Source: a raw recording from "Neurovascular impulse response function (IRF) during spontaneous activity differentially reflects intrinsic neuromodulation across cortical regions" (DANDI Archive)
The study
The authors use widefield imaging of dorsal cortex in awake, head-fixed mice to ask whether the coupling between spontaneous neuronal activity and haemodynamics depends on neuromodulation. Single cells are not resolved.

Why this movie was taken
It is one resting-state recording of many, not chosen for what it shows, and may be uneventful. Female Thy1-jRGECO1a mouse with an implanted cannula; window over one hemisphere, anterior up (the picture may be rotated or mirrored). No stimulus. Three panels show the same field: left, population neuronal calcium (jRGECO1a); middle, norepinephrine (GRAB-NE); right, total haemoglobin (blood volume, from reflectance; dilating vessels brighten). Grey is each pixel's clip median; brighter is more, darker less. Black to white: calcium -4.6 to +4.7% dF/F, GRAB -3.0 to +3.0% dF/F, haemoglobin -2.2 to +2.3 uM. A 54 s excerpt of a 10 Hz recording, 181 frames, 0.3 s apart; in the middle and right panels every other frame is interpolated. Fluorescence was corrected for haemoglobin absorption, but vessel artefacts can remain; motion and bleaching were not corrected. Spatial scale not recorded. Pupil, whisking and body movement were logged separately; pupil stayed at 16-22% of eye diameter (recording median 20).

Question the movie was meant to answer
How do spontaneous calcium, norepinephrine and blood volume vary over space and time, and how do they relate to one another?

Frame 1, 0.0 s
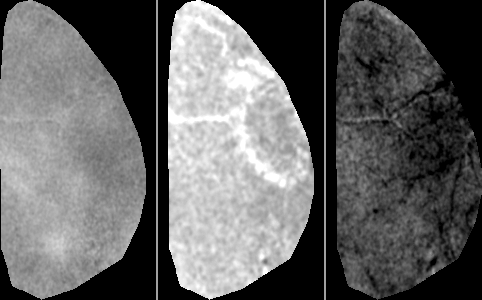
Pyramidal neurons across one dorsal cortical hemisphere are signalling here alongside the neuromodulatory input and blood vessels that serve them. Thy1-driven jRGECO1a reports their pooled calcium, mostly a proxy for spiking in cell bodies and neuropil. GRAB-NE reports extracellular norepinephrine, which comes from locus coeruleus axons that branch widely over cortex. Haemoglobin reports blood volume. In other work, local activity dilates arterioles within about a second or two, whereas norepinephrine can constrict them through adrenergic receptors on vascular muscle and also acts on neurons and astrocytes. The recording asks how these influences combine at rest.

At this moment the cortex pairs high norepinephrine with low blood volume: GRAB-NE is above its median nearly everywhere, while haemoglobin is below its median, most deeply in central-lateral cortex. Calcium stays near its median, slightly raised in posterior and medial cortex and lower laterally, so no strong widespread activation is under way. The pairing fits noradrenergic vasoconstriction, but one frame cannot show order or cause, and uncorrected bleaching could inflate early GRAB signal. The bright medial line in GRAB-NE follows a surface vessel and is probably residual haemoglobin artefact. The bright outline around lateral cortex follows no vessel in haemoglobin, so it is neither a vessel nor clear local release. The small pupil suggests fairly low arousal, although logged whisking and body movement are above their recording medians, so the mouse is not fully still.

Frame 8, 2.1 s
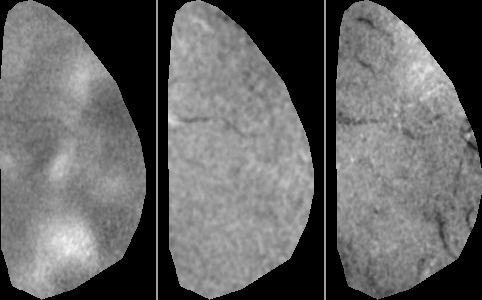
Local groups of pyramidal neurons activate in brief, shifting bursts, and one burst appears to be followed by a blood volume response. Calcium flares in posterior cortex at 0.3 s, then in anterior-lateral and central cortex by 1.2 s. By 1.8 s it has moved to medial and lateral patches, and at 2.1 s it returns posteriorly. Such patchy, sub-second activity is common in quiet cortex.

Haemoglobin recovers unevenly towards its median, then rises focally in anterior-lateral cortex by 1.8 s, about 0.6 s after calcium peaked there. That place and delay fit neurovascular coupling, probably arteriole dilation, though one pairing is weak evidence.

GRAB-NE falls from about 1.9% above median to median over about 1.8 s, almost everywhere, too abruptly for steady bleaching to be the main cause. Clearance of norepinephrine could relax vessels, but imperfect haemoglobin correction could also produce this opposition. The vessel line in GRAB-NE fades or inverts and the lateral outline fades with it, supporting artefact there.

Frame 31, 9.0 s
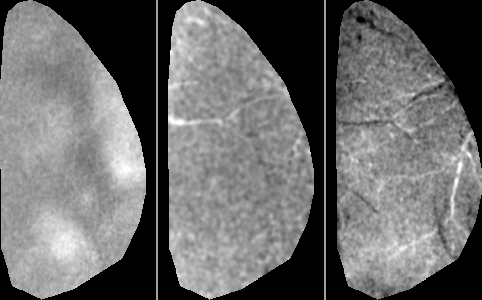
Pyramidal activity stays patchy, and blood volume follows it in place more than once. The anterior-lateral rise peaks at 2.4 s, 1.2 s after calcium peaked there: haemoglobin is raised across the hemisphere, but about twice as much in that patch. Lateral neurons flare at 3.3 s and more strongly at 5.7 and 7.2 s. Lateral blood volume exceeds the hemisphere mean about a second after each, although it was already relatively high before the 5.7 s burst. By 8.4 to 9.0 s a branching vessel at the lateral margin stands well above the tissue beside it. This is probably arterial dilation after the repeated bursts, though paired vessel edges elsewhere suggest slight brain movement.

Posterior neurons fall into probable local silence at 5.1 s, burst at 6.3 s and burst again with lateral neurons at 9.0 s.

Haemoglobin dips widely at 3.6 and 7.8 s while GRAB-NE rises, without matching widespread calcium activation. GRAB-NE falls again by 4.2 s, but at 8.4 s it is still rising although haemoglobin has recovered, so simple inverse contamination does not explain both. Norepinephrine pulses constricting vessels remain possible. Blood is sampled only every 0.6 s, too slowly for breathing (1 to 4 Hz in similar recordings, PMC10592480), so breathing could also appear as these dips.

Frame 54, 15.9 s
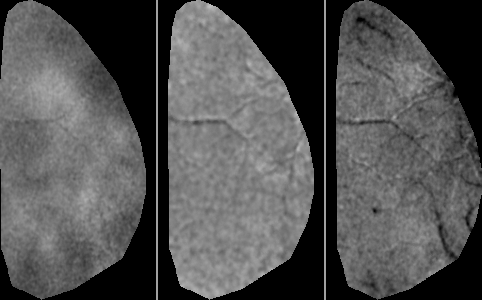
Pyramidal neurons give a further sign of neurovascular coupling in anterior-lateral cortex. Calcium there rises at 12.3 to 12.6 s and stays raised to 13.8 s. Blood volume in the same patch climbs above the rest of the hemisphere by 12.6 s, is most distinct at 13.2 to 13.8 s and is no longer distinct by 15.0 s. That overlap and lag suit arteriole dilation. The same neurons fire again at 15.3 s. The posterior-lateral calcium band at 12.6 s has no obvious matching blood response, so coupling looks uneven.

Posterior neurons swing from raised calcium at 13.5 s to well below median at 14.7 s, then mostly recover. This is probably a brief, synchronous silence, as in quiet wakefulness elsewhere; blood volume shows no matching posterior fall by 15.9 s.

GRAB-NE rises widely at 10.2 s as haemoglobin falls, but stays high at 10.8 s when haemoglobin has rebounded, and only returns to median by 11.4 s. Simple inverse contamination therefore cannot explain it all. At 13.2 to 13.8 s it again outlines lateral territory where calcium is low; the outline follows no vessel, and local norepinephrine release is uncertain. The lateral branching vessel stays brighter than neighbouring tissue until about 11.4 s and more weakly to about 15 s, even through haemoglobin dips, which favours a lasting dilation over pulsation alone.

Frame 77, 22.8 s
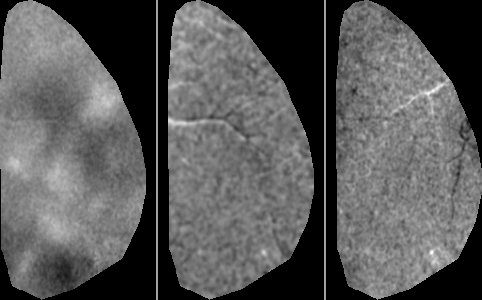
Pyramidal neurons produce the strongest run of activation so far, area by area rather than as one smooth wave. Medial neurons burst at 16.8 s and lateral neurons join by 17.1 s. At 17.4 s central-lateral activity continues while the posterior patch falls abruptly silent; by 17.7 s lateral and central-lateral calcium exceeds the display range. Posterior and medial neurons then burst at 18.3 s as lateral calcium drops below median. Logged body movement over 16 to 18 s is the highest so far, so movement or a brief rise in arousal may have helped recruit them. Blood volume rises laterally by 18.6 s, 0.9 s after the lateral burst, and almost everywhere by 19.2 s. That place and lag fit neurovascular coupling, but the rise is gone by 19.8 s, fast for vessel relaxation, so pulsation or other artefact may contribute.

The posterior patch, possibly visual cortex, keeps switching: silent at 19.5 s, active at 19.8 s, silent again at 21.3 s and active by 23.1 s after a weaker dip, without a clear matching blood response. A strong lateral burst at 21.0 s also leaves no focal blood rise, so coupling is uneven.

GRAB-NE and haemoglobin oppose each other again at 17.4 and 21.6 s, with GRAB-NE strongest along vessels at the second. Norepinephrine release remains unproven.

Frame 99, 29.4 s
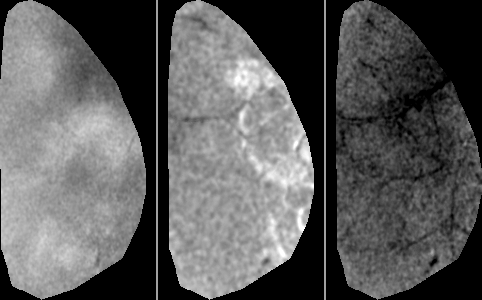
Pyramidal neurons fire two of the movie's strongest lateral bursts, and blood volume responds in the same territory. Calcium in central-lateral and lateral cortex exceeds the display range at 25.5 s, during the second largest bout of logged movement, and again laterally at 27.0 s. Lateral haemoglobin climbs above the hemisphere mean within 0.6 to 0.9 s of the first burst, stays there, and peaks at 28.2 s, 1.2 s after the second. This persistent, local rise is good evidence for neurovascular coupling, probably arteriole dilation summing over successive bursts.

Activity then moves on: at 27.3 s medial-central and posterior-lateral neurons burst while lateral and anterior-lateral neurons have just fallen silent, and by 28.2 s most calcium has collapsed. The posterior patch goes from deep suppression at 24.0 s to strong activity by 24.9 s and is silent again at 28.5 s. Lateral neurons burst once more at 29.1 s.

By 29.4 s haemoglobin is far below median almost everywhere, most deeply along vessels, although calcium is raised. That reversal is probably too fast for vessel relaxation alone, so pulsation or movement likely contributes. GRAB-NE is highest in an anterior-lateral patch and along the lateral outline, which follow no haemoglobin vessel and brighten together as lateral blood volume falls. A haemoglobin-correction error is therefore more likely than local norepinephrine release.

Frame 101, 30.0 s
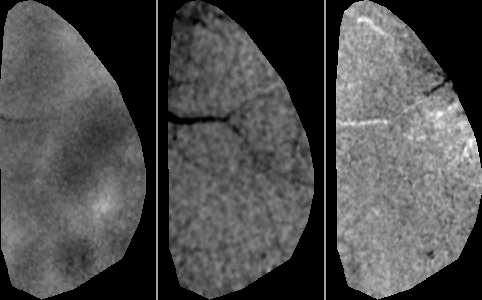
Central-lateral pyramidal neurons fall abruptly from activity into probable local silence. Calcium there is raised at 29.4 s but below median in part of the territory by 29.7 s, and the suppression widens into a lateral band by 30.0 s. The posterior patch is still active at 29.7 s, then is suppressed 0.3 s later, while a small posterior-lateral focus stays active. Neighbouring populations are therefore switching out of step rather than following one global arousal change.

Blood volume rebounds from its deep deficit to around or above median across most of cortex within 0.6 s, as GRAB-NE drops below median. GRAB-NE is darkest along the vessel where haemoglobin is now brightest, and a faint dark line there crosses calcium too, so residual blood absorption probably dominates. The anterior-lateral GRAB-NE patch and lateral outline have vanished together as blood volume recovered, as expected for a correction error.

Raised haemoglobin spots lie within the lateral territory active at 29.4 s. They could be a coupled blood response, but the global rebound is too fast to attribute to dilation alone.

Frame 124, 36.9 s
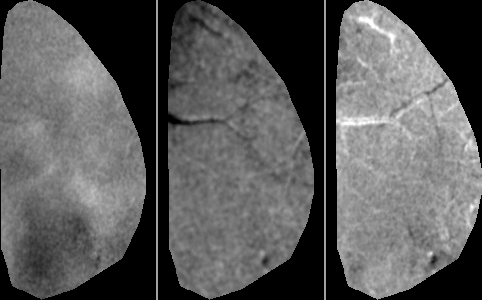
Posterior pyramidal neurons produce the movie's starkest switch from synchronous firing to silence. Lateral and posterior neurons burst together at 30.6 s, and lateral blood volume is focally raised at 31.8 s, 1.2 s later. At 31.2 s calcium is high in central and posterior-lateral cortex and low posteromedially; by 32.4 s the posterior pattern has reversed. A strong posterior burst at 33.3 to 33.6 s then gives way, within 0.9 s, to a sharply bounded silence while cells along its anteromedial border stay active. By 34.8 s the silence fills posterior cortex, about a fifth of the hemisphere lying at or below the display range. It breaks almost at once: calcium is near median at 35.1 s, low at 35.7 s, high again at 36.0 s, and below median at 36.9 s. Withdrawn shared drive or local inhibition could produce these swings; the border probably follows a functional area, possibly visual cortex.

GRAB-NE stays near median through the burst and modestly below it at the deepest silence, so no obvious norepinephrine pulse accompanies this switch. The lateral outline is dark at 32.4 s, when lateral blood volume is raised.

Blood volume is modestly raised widely by 35.4 s, a plausible coupled delay, but shows no clear posterior focus. By 36.6 s the rise favours anterior vessels, where GRAB-NE darkens, again suggesting absorption, and paired vessel edges suggest slight movement.

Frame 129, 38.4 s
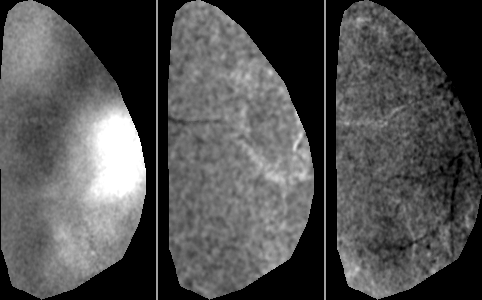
Lateral pyramidal neurons jump from relative silence into the strongest burst yet. A lateral band, possibly somatosensory cortex, is mostly below median from 37.2 to 38.1 s, while neurons along its medial border stay active as a narrow strip. By 38.4 s, calcium across much of the territory exceeds the display range, over about 8% of the hemisphere. So abrupt an onset suggests synchronous recruitment, perhaps by thalamic input or recurrent excitation after a shared pause. Logged whisking and body movement are near their recording medians over 38 to 40 s, so no large movement accompanies it, although such averages could hide a brief twitch.

Posterior silence deepens again at 37.5 s, then lifts by 38.4 s, with a rebound patch at the posterior edge at 38.1 s.

Blood volume falls widely from 37.8 s and is deeply low laterally at 38.4 s. This fall precedes the burst, so it is not a response to it; coupled dilation would be expected only later. GRAB-NE shows no matching patch. Its lateral outline is bright while blood volume there is low, following no vessel, which supports a correction error rather than release.

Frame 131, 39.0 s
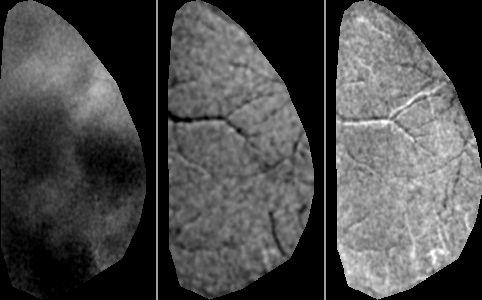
Lateral pyramidal neurons end their strong burst almost at once and fall into probable synchronous silence. Calcium there drops from beyond the display range to near or modestly above median by 38.7 s, with a posterior-lateral patch still active, then well below median by 39.0 s. The sensor's half-decay is 110 to 180 ms in Thy1-jRGECO1a lines (PMC6181368), so a drop this fast implies that firing stopped abruptly, perhaps through recruited inhibition or adaptation after shared excitation. Posterior neurons also fall silent again, with a sharp lateral edge that supports a functional-area border. Calcium stays raised in anterior cortex and rises anterior-laterally, so this is not a uniform shutdown or one global artefact.

Blood volume swings from deeply low to above median almost everywhere within 0.6 s. Coupled dilation to the burst may be starting, but a rise this fast and widespread cannot be credited to it. GRAB-NE dims most along vessels, again favouring residual absorption over norepinephrine loss, and paired vessel edges suggest slight movement. The bright lateral GRAB-NE outline disappears as blood volume recovers, again opposing it as a correction error would.

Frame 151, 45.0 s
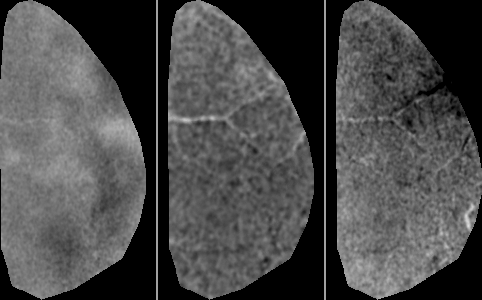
Pyramidal populations leave the hemisphere-wide low for local alternation, with mean calcium mostly below its earlier level. Calcium is near median across most of cortex by 39.9 s, with a rebound at the posterior edge, so the widespread silence was transient. Anterior-lateral and central-lateral neurons are active at 41.1 s; the posterior patch falls deeply silent at 41.7 s inside much the same round border, and is active with central-lateral cortex at 42.9 s. By 45.0 s only a lateral focus stands out and posterior silence is shallow.

The strongest lateral burst leaves no clear focal blood response: lateral haemoglobin recovers from its deep low to barely above the hemisphere mean at 39.6 s and is near median by 41.1 s. Vessels probably integrate activity over a second or more, so a brief burst followed by silence may give little net drive. The wide rise at 43.8 to 44.4 s could follow the 42.9 s activity, but does not match its patches.

GRAB-NE sinks to its lowest point of the movie at 39.6 s, nearly 2% below median, then recovers within about a second while haemoglobin falls back. So quick a dip and return could be reduced norepinephrine, but the opposition to blood also fits absorption. Its lateral outline is dark at 39.6 and 44.4 s, when lateral blood volume is raised.

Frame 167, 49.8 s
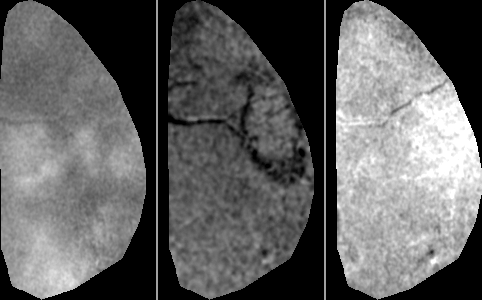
Lateral pyramidal neurons provide the strongest neurovascular coupling candidate so far. Calcium rises anterior-laterally at 48.3 s and becomes a strong lateral burst at 48.6 to 49.2 s. Haemoglobin there is at median at 48.6 s and already rising at 49.2 s; by 49.8 s the burst has mostly faded and lateral blood volume stands nearly 1 µM above the hemisphere mean, the clearest focal rise yet. Place and order fit arteriole dilation; the weaker widespread rise is less specific. The burst spans three samples, giving vessels more sustained drive than the single-sample burst of 38.4 s.

Earlier, medial and central-lateral neurons go from deep silence at 45.6 s to a strong burst at 45.9 s, a likely rebound from a shared pause. It narrows to a central-lateral focus by 46.5 s, as the posterior patch falls into round, sharply bounded silence. Widespread blood volume is raised by 47.4 s, strongest centrally to laterally, only partly matching the burst. Posterior neurons are active again at 49.8 s, so strong local alternation has resumed.

GRAB-NE rises briefly across the hemisphere at 45.6 s and is back below median by 46.2 s, too fleeting to show norepinephrine release; it then stays mostly low. Its lateral outline darkens at 47.4 and 49.8 s, when lateral haemoglobin is high, as expected for a blood-related artefact. Paired vessel edges still suggest slight movement.

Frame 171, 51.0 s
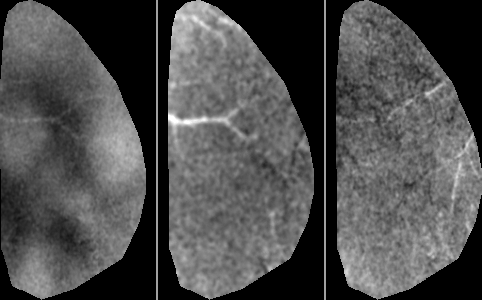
The lateral blood response now includes probable arterial dilation, strengthening the coupling candidate. Lateral tissue blood volume is as high at 50.4 s as at 49.8 s, and a bright vessel tree converging on the lateral margin, resembling middle cerebral artery branches, stands out increasingly within it. It was indistinct from its surroundings up to 49.2 s. By 51.0 s tissue blood volume has fallen to near or below median, while the branches remain raised. In other work, dilation starting in small vessels spreads rapidly along arteries through endothelial gap junctions (PMC12337775). That may be happening here, although tree and tissue rise too close together to order them. The same tree was raised from 8.4 s, after earlier lateral bursts, so it probably recurs with sustained lateral drive.

Pyramidal populations keep switching out of step. Posterior neurons go from active to deeply silent by 50.4 s, partly rebound at 50.7 s, then fall silent again as lateral neurons reactivate. The anterior-lateral burst at 50.1 s is brief.

GRAB-NE rises by 51.0 s as haemoglobin falls, most anteriorly, so norepinephrine release remains unproven. Its dark lateral outline is strongest at 50.4 s and nearly gone by 51.0 s, tracking regional blood volume without tracing the arterial tree, so it is probably a correction artefact.

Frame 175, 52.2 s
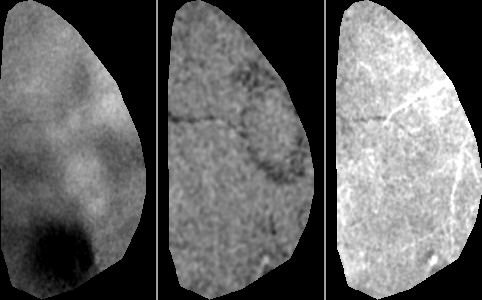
Pyramidal neurons recruit one another across nearly the whole hemisphere, then break up into local silence. Calcium jumps by 51.3 s, most strongly in medial and posterior-medial cortex, where it had been low, suggesting rebound from a shared pause. By 51.6 s this burst is fading; a lateral patch is silent at 51.9 s, and the posterior patch plunges below the display range by 52.2 s. Its sharp border, beside active central-lateral neurons, again points to a functional area, possibly visual cortex.

Blood volume stays low through 51.6 s, then is high almost everywhere by 52.2 s, including over the silent posterior patch. That lag and breadth fit coupled dilation to the widespread burst, though pulsation may add to it. The lateral arterial branches stay raised even while tissue is low, supporting dilation there.

GRAB-NE shows no widespread rise with the burst. Its anterior elevation and bright medial vessel are gone by 51.6 s, before haemoglobin recovers, so simple opposition to regional blood volume cannot explain everything. The dark lateral loop returns when blood volume is high, as expected for an artefact.

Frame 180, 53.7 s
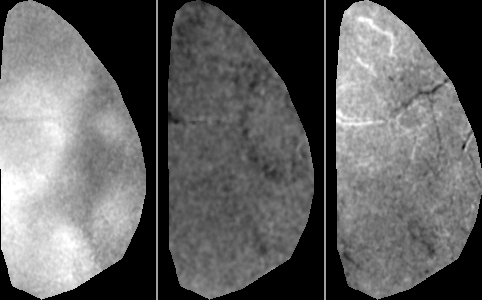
Pyramidal neurons repeat the silence-to-burst cycle, ending in another widespread medial and posterior activation. The posterior patch rebounds by 52.5 s just as lateral and anterior-lateral neurons fall silent. Activity then returns in anterior-medial cortex and a lateral band at 52.8 s. By 53.4 s the posterior patch is deeply silent again within much the same sharp border, and it joins the broad burst 0.3 s later. This recurrence fits shared pauses followed by synchronous recruitment, probably through thalamocortical and recurrent excitation.

Blood volume subsides over about a second towards median, staying raised anteriorly, as a fading response to the 51.3 s burst might. The lateral arterial branches fade too. Any response to the final burst would come after the excerpt ends.

GRAB-NE drops about 1% between 52.8 and 53.4 s, most in anterior cortex, where haemoglobin is still well above median. In that region residual blood absorption is as good an explanation as reduced norepinephrine. Elsewhere haemoglobin falls at the same time, so simple inverse contamination does not explain the whole drop. Its dark lateral outline weakens as lateral blood volume returns towards median.

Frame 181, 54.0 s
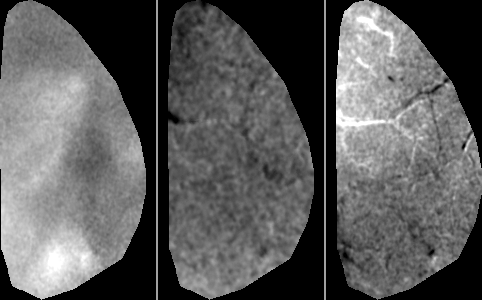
Pyramidal neurons end the medial burst within 0.3 s, while the posterior patch, possibly visual cortex, keeps firing. Calcium drops from beyond the display range to modestly raised medially, stays bright in a compact posterior focus, and sinks further below median in central-lateral cortex. A narrow strip along that territory's medial border remains active. Shared recruitment has therefore broken up again into local states, probably as inhibition or adaptation stops firing at different times.

Blood volume now splits: it is raised in anterior-medial tissue and a branching vessel from the midline, but below median posteriorly. This is too early, and largely in the wrong place, to be a response to the final burst. The anterior rise could follow the 52.8 s anterior-medial activity, though pulsation remains possible.

GRAB-NE stays lowest anteriorly and at the medial end of that bright vessel. This overlap favours residual blood absorption there, so the excerpt ends without a convincing norepinephrine change.

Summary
Pyramidal neurons share thalamocortical and recurrent input, so neighbours tend to fire and pause together, while blood vessels respond more slowly to local activity and neuromodulators. Here, at low pupil size, calcium formed shifting patches rather than one hemisphere-wide state. Activity moved from medial to lateral to posterior cortex at 16.8 to 18.3 s, with the posterior patch silent in between. Lateral neurons fired their strongest bursts at 25.5, 27.0 and 38.4 s. A posterior patch repeatedly alternated between bursts and probable silence, most starkly from 33.6 to 34.8 s. Nearly the whole hemisphere activated at 51.3 s, and a medial-posterior burst at 53.7 s broke up by 54.0 s. Mean calcium was higher when the mouse moved more (r about 0.67 over 2 s averages, slow trend removed).

Blood volume followed local activity by roughly one second, but also swung globally too fast for dilation alone. Across the excerpt GRAB-NE drifted down by about 1.3% (first to last third) while haemoglobin rose by about 0.6 µM.

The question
The movie answers partly. Calcium variation is clear: local, sub-second and out of step between areas. Once hemisphere-wide changes and drift are removed, blood volume at each site correlates with its own calcium, most strongly about 0.9 s later (r about 0.26; slightly negative between mismatched sites). Hemisphere-wide means show no such relation. Much of the global blood signal is probably not coupling: 0.6 s sampling is too slow for breathing, which similar studies filter out (PMC10592480). The clearest single responses are lateral, at 25.5 to 28.2 s and 48.6 to 49.8 s.

Norepinephrine's role is not resolved. The slow fall in GRAB-NE parallels a shrinking pupil and rising blood volume, which fits waning norepinephrine and relaxing vessels, but bleaching was not corrected and the pupil match disappears without the trend. Without drift, GRAB-NE opposes haemoglobin only weakly (r about -0.2 to -0.3). In another mouse, a mutant sensor that cannot report norepinephrine still followed the pupil (r about 0.85) and opposed blood volume, so such matches cannot be credited to release. In other work, activity-independent GFP explained much of several GRAB responses, including that for norepinephrine (PMC12119086). A lateral GRAB-NE outline follows no vessel, inversely tracks lateral blood volume (r about -0.77) and is probably a correction error.

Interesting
1. Posterior neurons repeatedly fall silent within much the same sharp border (17.4, 34.5, 41.7, 52.2, 53.4 s). A functional area, possibly visual cortex, may enter its own off-state. I am confident of the recurrence, not of the area or mechanism. Most silences last one sample, so no rhythm can be read; visual cortex of awake mice shows spontaneous 5 Hz bouts (PMC12894671), which this sampling would disguise. Retinotopic mapping with faster imaging and laminar electrodes would test this.

2. The strongest lateral burst (38.4 s) left no clear focal blood response, nor did one at 21.0 s, whereas bursts at 25.5 to 27.0 s and 48.6 to 49.2 s did. Vessels may integrate sustained or repeated firing, or depend on their starting state. Confidence is low with few events. Graded optogenetic bursts at different baseline volumes would test this.

3. One lateral arterial tree rose above its tissue after lateral bursts twice, from 8.4 to 11.4 s and 49.8 to 52.8 s, outlasting the tissue rise at 51.0 s. This could be dilation spreading along arteries, with moderate confidence in dilation and low confidence in direction. Two-photon diameter measurements along arterioles and surface arteries, with movement and breathing recorded, would test it.

